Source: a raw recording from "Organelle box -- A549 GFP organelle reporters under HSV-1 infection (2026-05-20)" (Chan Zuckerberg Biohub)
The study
Live A549 human lung adenocarcinoma cells, each well carrying one GFP-tagged organelle marker, were left uninfected or given mCherry-tagged herpes simplex virus 1 (HSV-1) at MOI 3 and imaged on a spinning-disk confocal. The collection lets organelle reporters be compared with and without infection.

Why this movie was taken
It is one of 16 fields from infected well B4 with the VPS35 marker; 9 fields of uninfected well A4 are the control. It was not chosen for what it shows. Top left: GFP-VPS35 (retromer / endosomes), maximum projection that may not span the whole cell depth. Top right: label-free phase reconstructed from brightfield, one plane. Bottom left: viral mCherry, which fills infected cells, one plane. Bottom right: Hoechst (DNA), one plane. Eight frames, at 0, 3, 6, 9, 12, 15, 18 and 21 h after virus was added; 0.349 µm per pixel. Contrast is fixed, with gamma 0.7; the brightest parts can saturate. Bleaching, drift and focus are uncorrected. Cells can move, divide or detach unseen between frames, and fields of one well may overlap.

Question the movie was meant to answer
Do the VPS35 signal, cell shape, nuclear DNA stain and viral mCherry change over 21 h after virus addition, and if so when and in which cells?

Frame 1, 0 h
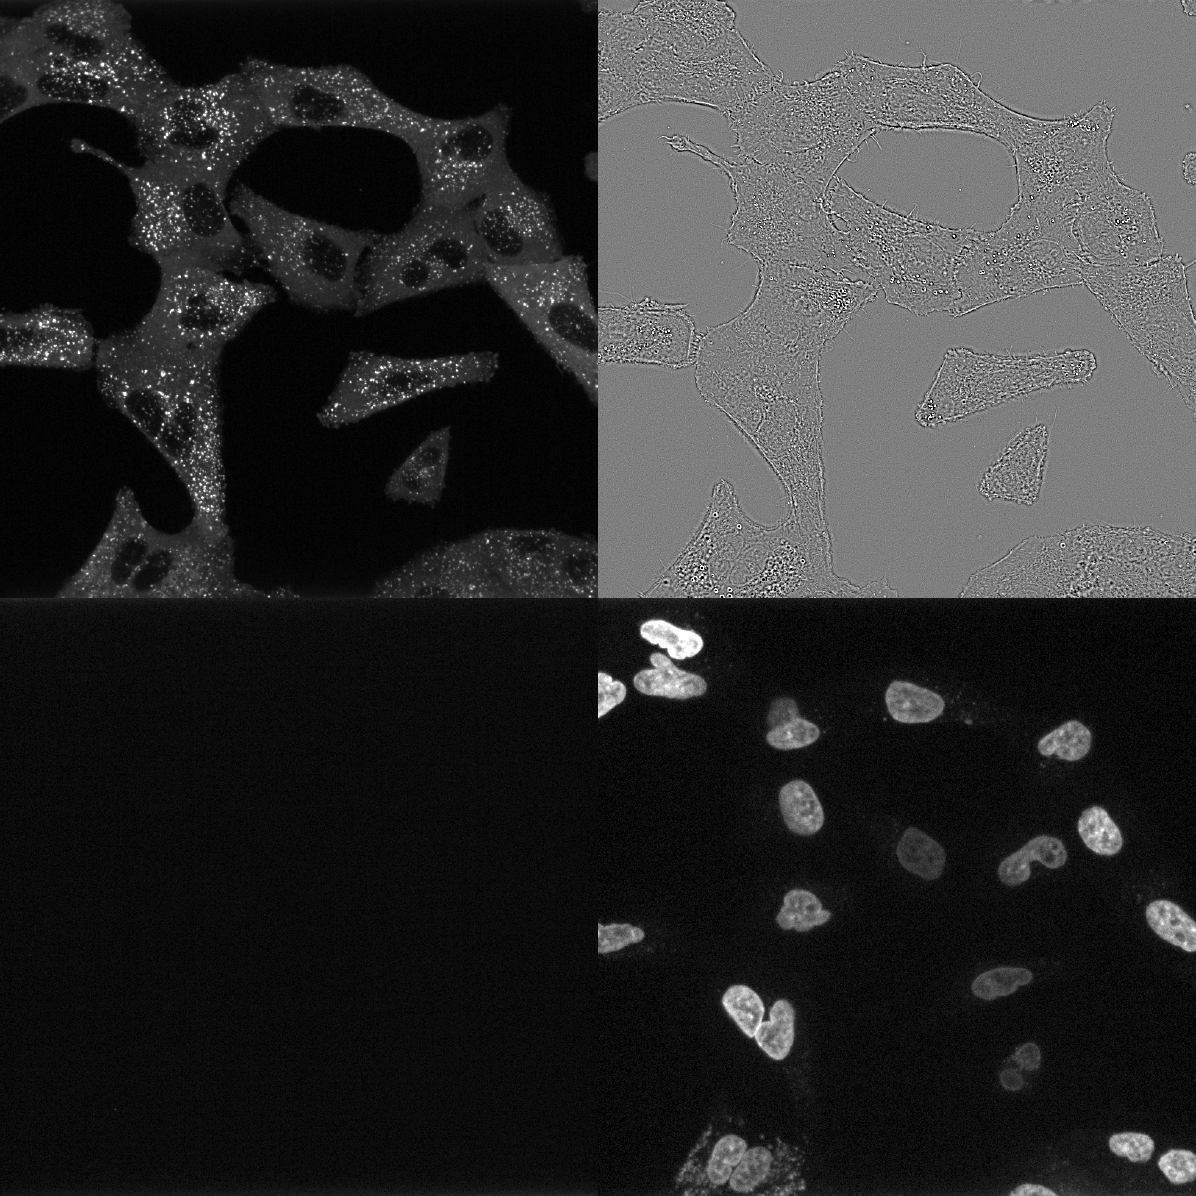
These A549 lung carcinoma cells are sorting membrane cargo through their endosomes, and HSV-1 has only just been added. VPS35 is the core subunit of retromer, which is known from other work to be recruited from the cytosol onto endosomes, where it rescues receptors and transporters from lysosomal degradation and returns them to the Golgi or plasma membrane. Both pools are visible here: GFP-VPS35 forms many discrete puncta, often denser on one side of the nucleus, over a diffuse cytosolic haze that is excluded from nuclei. Its brightness differs between cells, probably through uneven reporter expression.

The cells are flat, spread and joined into a loose network with open gaps, plus a few isolated cells. Hoechst shows textured interphase chromatin with dark areas that are probably nucleoli. Some cells hold paired or lobed nuclei, and one small isolated cell has two small, faint nuclear bodies, so irregular nuclei predate any viral effect.

Viral mCherry is undetectable, as expected: the incoming genome must reach the nucleus and be expressed before the reporter accumulates. This does not tell us which cells have taken up virus. The experiment now asks whether retromer endosomes, adhesion and chromatin change as each cell becomes mCherry-positive.

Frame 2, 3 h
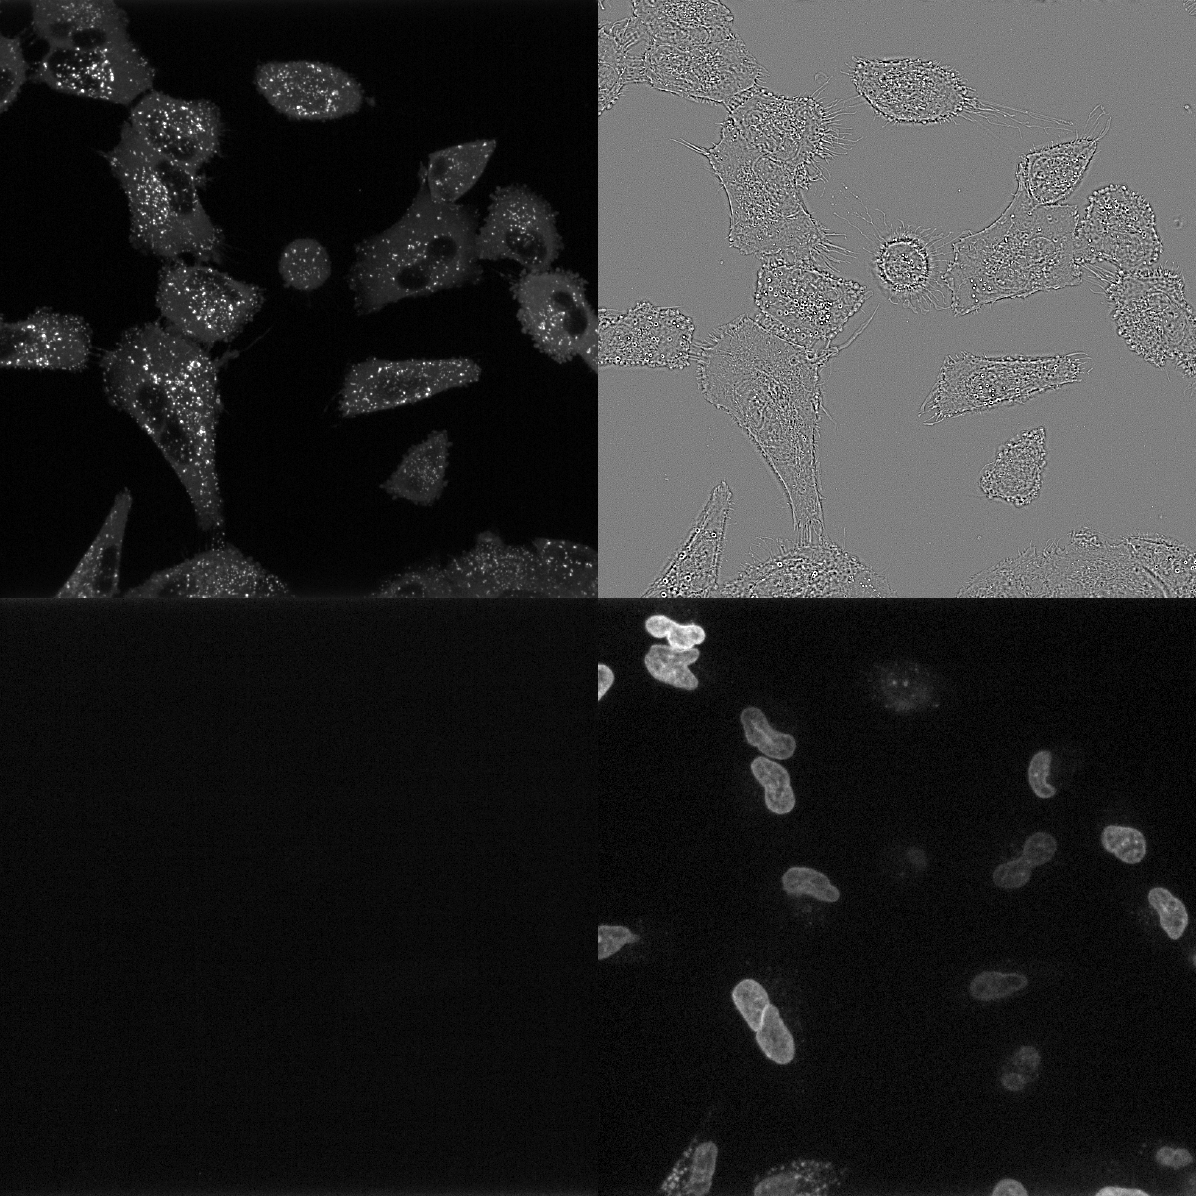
The cells are pulling in and losing contact with one another while viral mCherry is still essentially undetectable; only the elongated cell, and more weakly one newly rounded cell, rise a trace above background. The network around the large gap has broken into separate cells, several of which keep fine processes, probably retraction fibres still stuck to the substrate. One cell that lined the gap has become a small sphere surrounded by such fibres. The elongated cell keeps its shape but loses about a quarter of its footprint, and the small isolated cell hardly changes. Actomyosin contraction with weakened adhesion would explain this. Cell-covered area falls by about 25%, whereas three uninfected fields gain 9-15% over the same interval, so ordinary imaging stress is an unlikely cause. An early effect of the virus is more likely, although only one well of each was compared and a reaction to the virus inoculum itself remains possible.

VPS35 stays on distinct puncta, now crowded into smaller footprints, so retromer has not visibly left endosomes. Many nuclei look narrower or more folded, perhaps because they lost the tension of spreading. Hoechst is dimmer, but its texture has not measurably changed, so there is no sign yet of chromatin reorganisation. The very faint DNA in the upper detached cell and the sphere may simply reflect nuclei lifted out of the single plane, not DNA loss.

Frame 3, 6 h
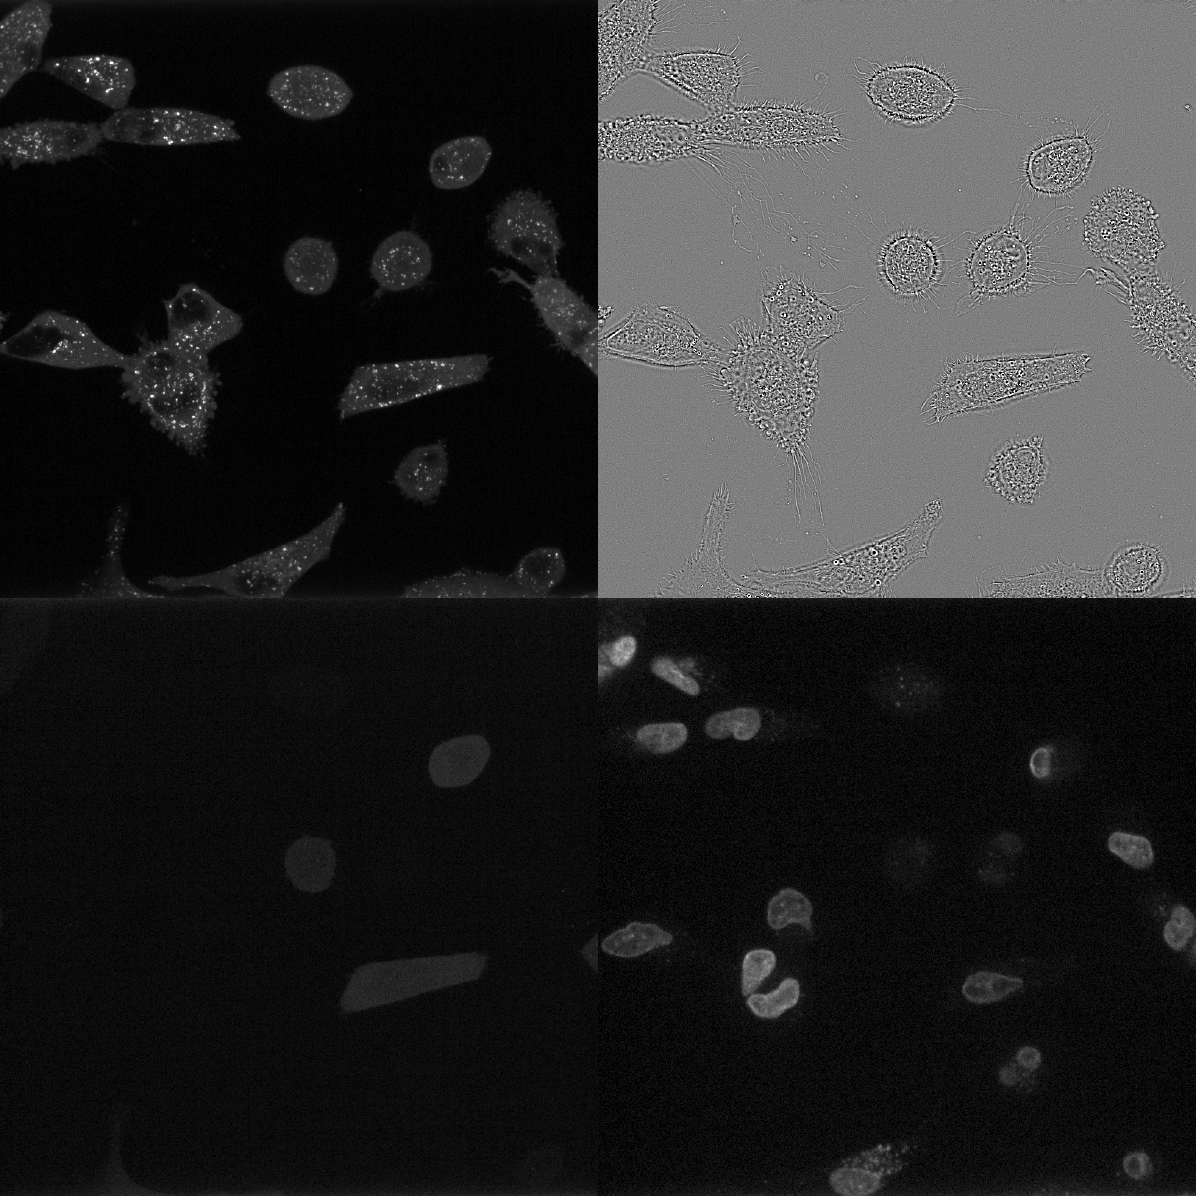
The first infected cells have now made enough viral mCherry to see clearly, so viral genes are being expressed in at least three of them: the earlier sphere, the small upper cell that has just separated from its larger neighbour, and the elongated cell. The signal is dim and fills each cell evenly, as expected for a freely diffusing reporter. A few cells at the edges are fainter still, and the upper detached cell shows only a trace. Staggered onset probably reflects differences in viral dose, entry time or cell state.

Contraction is now at its steepest: cell-covered area has fallen by about a third since 3 h, partly because cells move out of view, while uninfected fields keep filling. The left-hand network breaks into narrow fragments that leave fibres on the substrate, and the lower cell of a remaining left pair shortens and is covered in rounded blebs, a usual sign of a contracting cortex. Rounding and reporter expression are not tightly coupled. The elongated cell is mCherry-positive yet still spread, while the large neighbour has collapsed into a ball without clear mCherry, so viral effects below the reporter's threshold are the likelier explanation there.

VPS35 puncta persist in the elongated and upper positive cells, so early viral expression has not abolished retromer endosomes; the sphere shows mostly haze, with about a third of its 3 h density of distinct puncta. The upper positive cell's DNA is a small, rim-bright body, perhaps marginated chromatin or a partial optical section. The collapsed neighbour's faint nuclei may lie out of plane.

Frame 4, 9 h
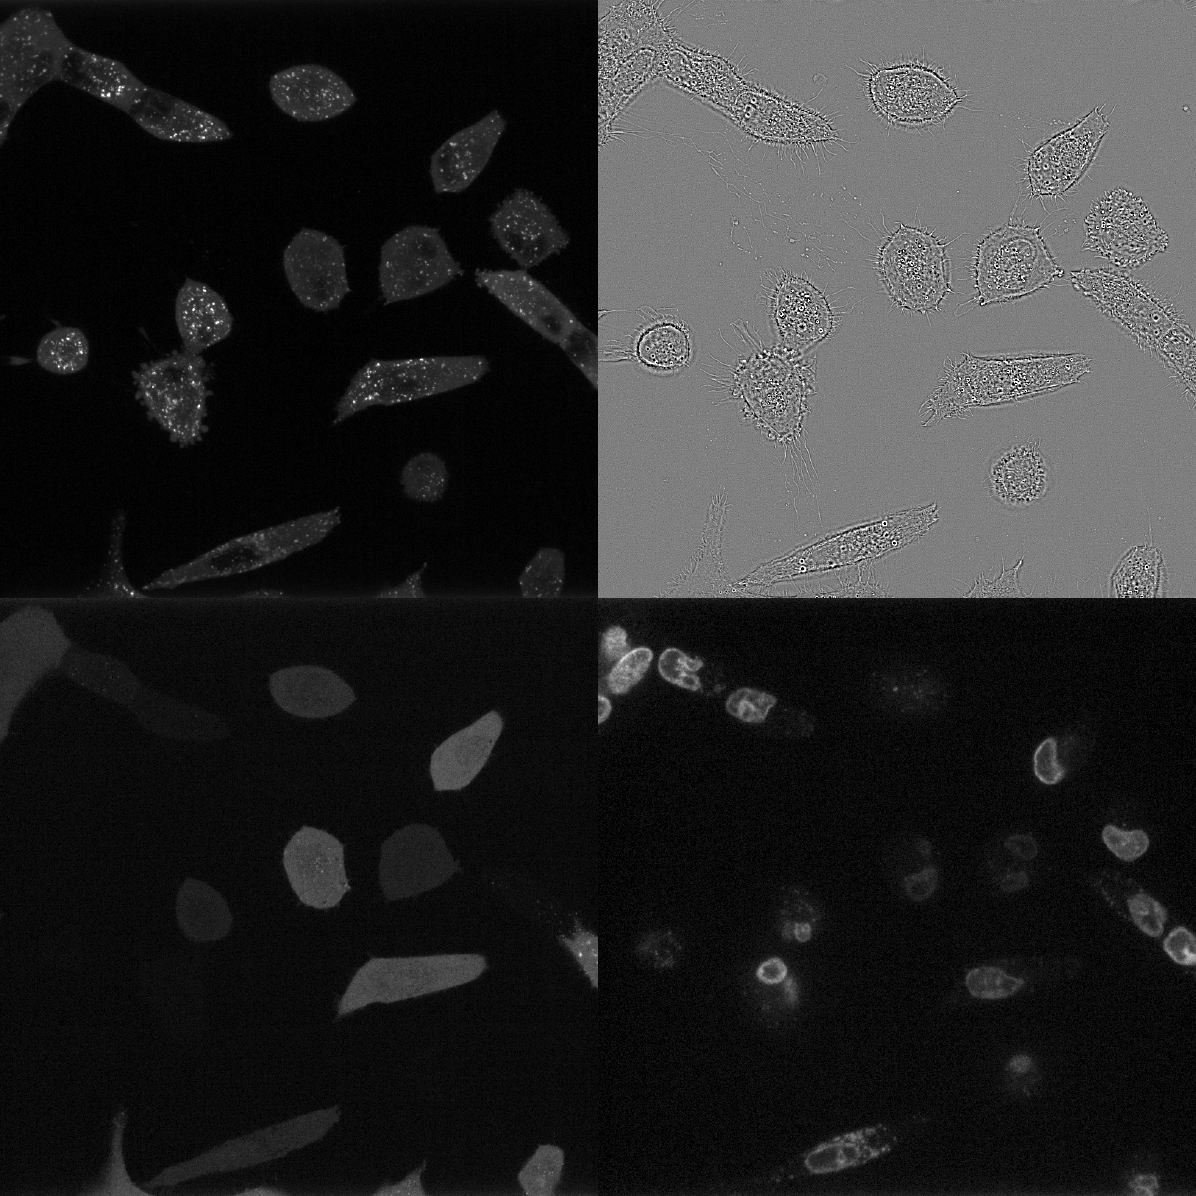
Viral gene expression has spread to most cells and intensified in those that started first. The earlier sphere, the small upper cell and the elongated cell are now clearly brighter in mCherry. The upper detached cell, the collapsed neighbour, the lower spindle-shaped cell, the left network and the upper cell of the left pair have become dimly positive, so the neighbour's earlier collapse probably preceded detectable reporter in an infected cell. The right-hand elongated cell and the middle network cell, barely positive overall, already hold small mCherry puncta. Both touch a brighter cell, so uptake of mCherry-containing material from it is one possible source.

Rounding is partly reversible: the sphere and neighbour have spread again into angular shapes and the small upper cell has elongated, all while expressing mCherry, so they were not dying. Meanwhile the far-left cell has pulled into a ball without clear mCherry, and the pair's lower cell still blebs.

Nuclei in the upper-left group have changed from fairly even Hoechst to bright rims and strands around dark spaces, and rims also sharpen in the small upper cell and spindle. Nuclear texture across the field rises by about 80% from 6 h, while uninfected nuclei stay even. HSV-1 replication compartments are known to push host chromatin outward [PMC6832731], the likely cause here, although mCherry is still faint in the network and folding could contribute. VPS35 puncta persist even in bright mCherry cells. The former sphere regains some of its puncta, whereas the spindle has lost most of its larger bright ones and the neighbour's thin out.

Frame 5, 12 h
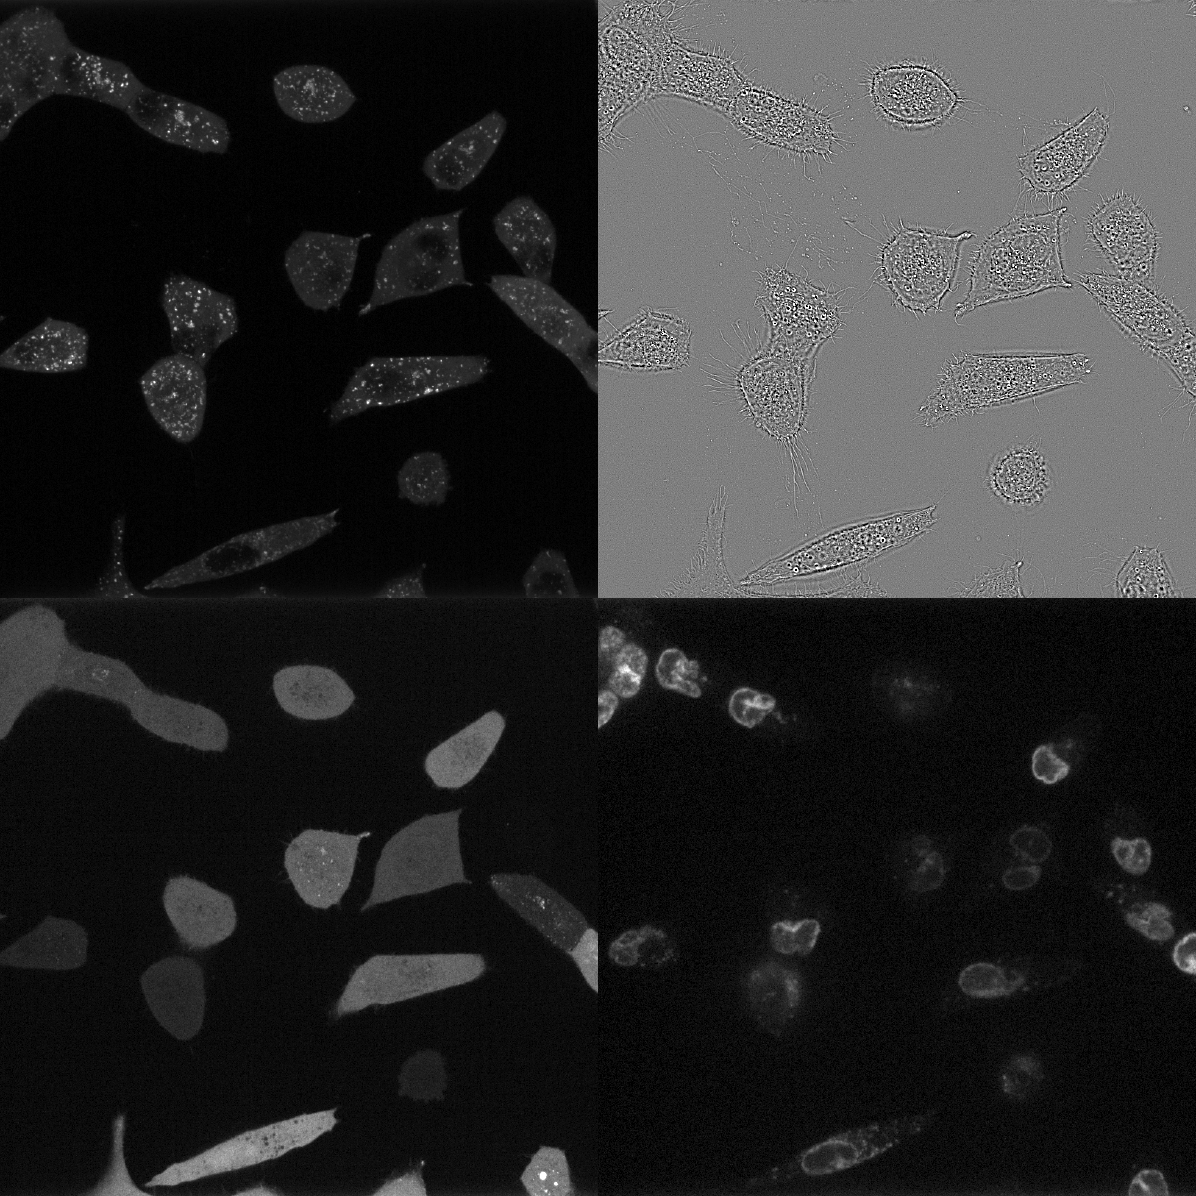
Viral gene expression is now nearly field-wide, with each cell following its own clock. The left-hand network and the earlier positive cells have brightened, and the lower spindle has jumped about eightfold from dim to the brightest whole cell. The far-left cell and the small isolated cell are newly, dimly positive, and the lower cell of the left pair has risen from barely detectable. One cell touching the right-hand elongated cell still lacks clear mCherry, so it is either uninfected or lagging.

Some infected cells also begin to sort their cytoplasm into compartments: the right-hand elongated cell, the middle network cell and the former sphere hold mCherry-bright puncta, while the spindle holds small mCherry-excluding vesicles.

The far-left cell has respread from a ball as its reporter appeared, and the collapsed neighbour has flattened into an angular shape. Contraction therefore remains reversible during infection. Their nuclei are clearer again, supporting the earlier out-of-plane explanation. The neighbour's nuclei now show thin DNA rims around dark interiors, consistent with replication compartments displacing chromatin. Field-wide, nuclear texture is about twice that of uninfected cells.

VPS35 puncta persist in most cells. In the spindle they stay small and dim, much as at 9 h, so the loss of its large bright puncta came before the mCherry surge. In the end cell of the network some puncta have instead gathered into a cluster beside the nucleus. Bright mCherry cells with many puncta argue against a simple dose effect.

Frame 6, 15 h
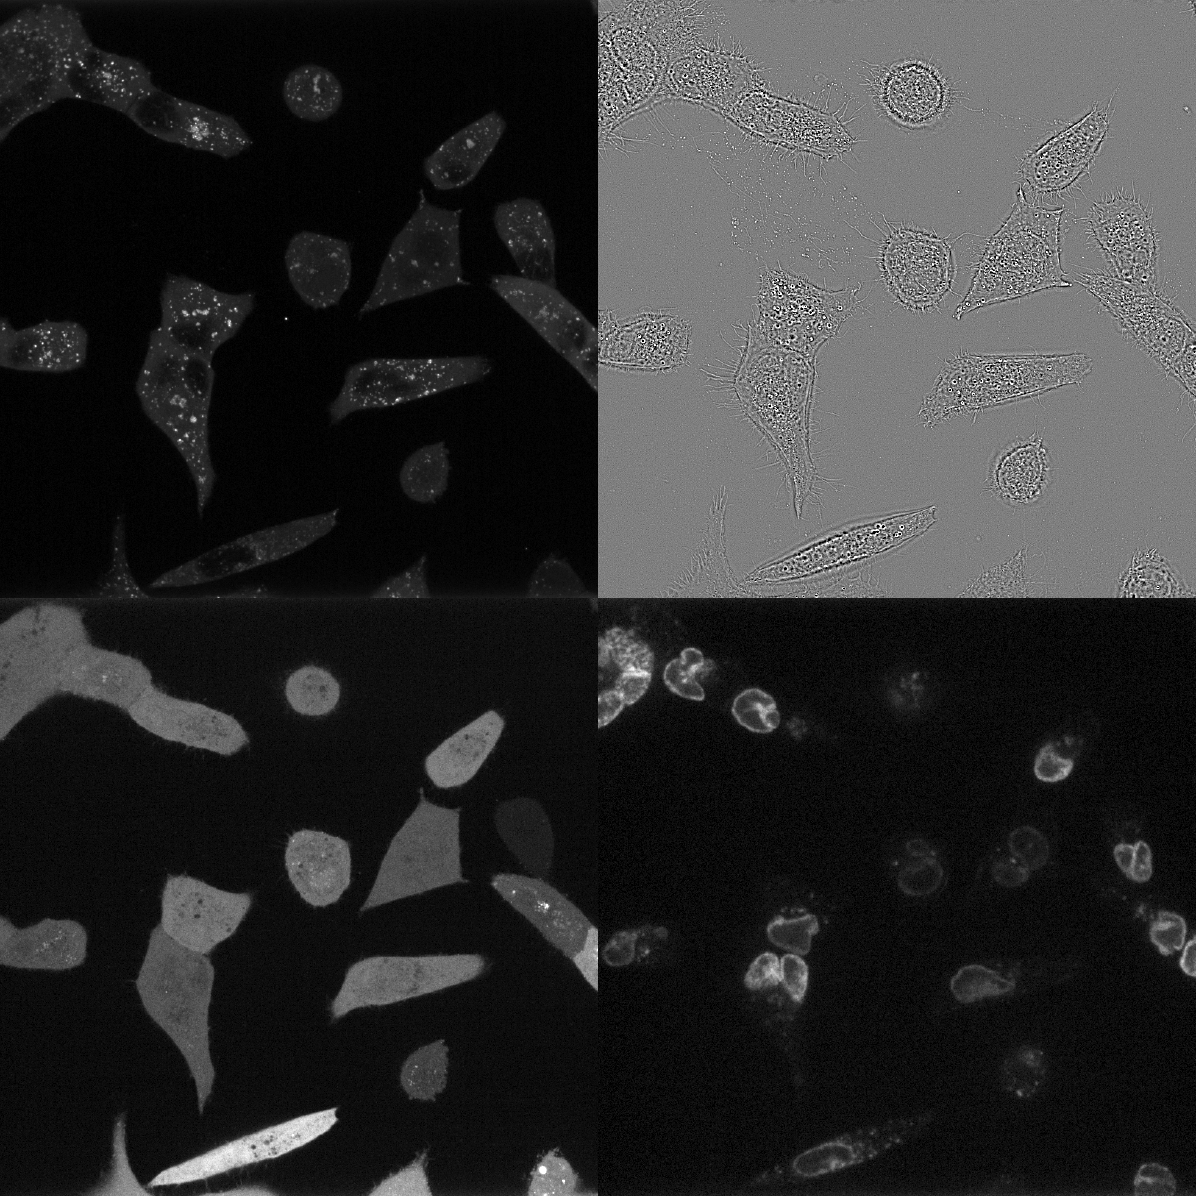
Viral gene expression has reached the last negative cell: the one touching the right-hand elongated cell is now faintly mCherry-positive, so it was lagging or was infected later by spread. Late starters rise most, three- to fourfold, including the far-left cell, the lower cell of the left pair and the small isolated cell. The central elongated and small upper cells rise only by about a fifth, so their reporter accumulation is slowing, while the spindle keeps brightening.

Shape remains uncoupled from viral load. The lower cell of the pair extends a long tail as its mCherry rises, whereas the upper detached cell contracts from an oval into a ball.

The pair's upper nucleus now has a clearer DNA rim around a dim interior, and a left-network nucleus looks rounder, supporting chromatin displacement by replication compartments. In the corner cell the nuclei are instead coarsely granular and pressed together. The lower cell's paired nuclei probably sharpened because spreading brought them into plane.

Retromer endosomes are coarsening: VPS35 puncta persist in most cells, but the upper detached cell, the small upper cell and the end cell of the network each gather some into bright clumps beside the nucleus. Faint Hoechst-stained material lies in the same places. HSV-1 takes its envelope from recycling endocytic membranes [PMC8262985], so assembly sites are possible, but Hoechst held in endosomes or lysosomes is equally plausible. More cells now show mCherry-excluding vesicles, perhaps vacuoles or lipid droplets, alongside mCherry puncta that may be reporter in lysosomes.

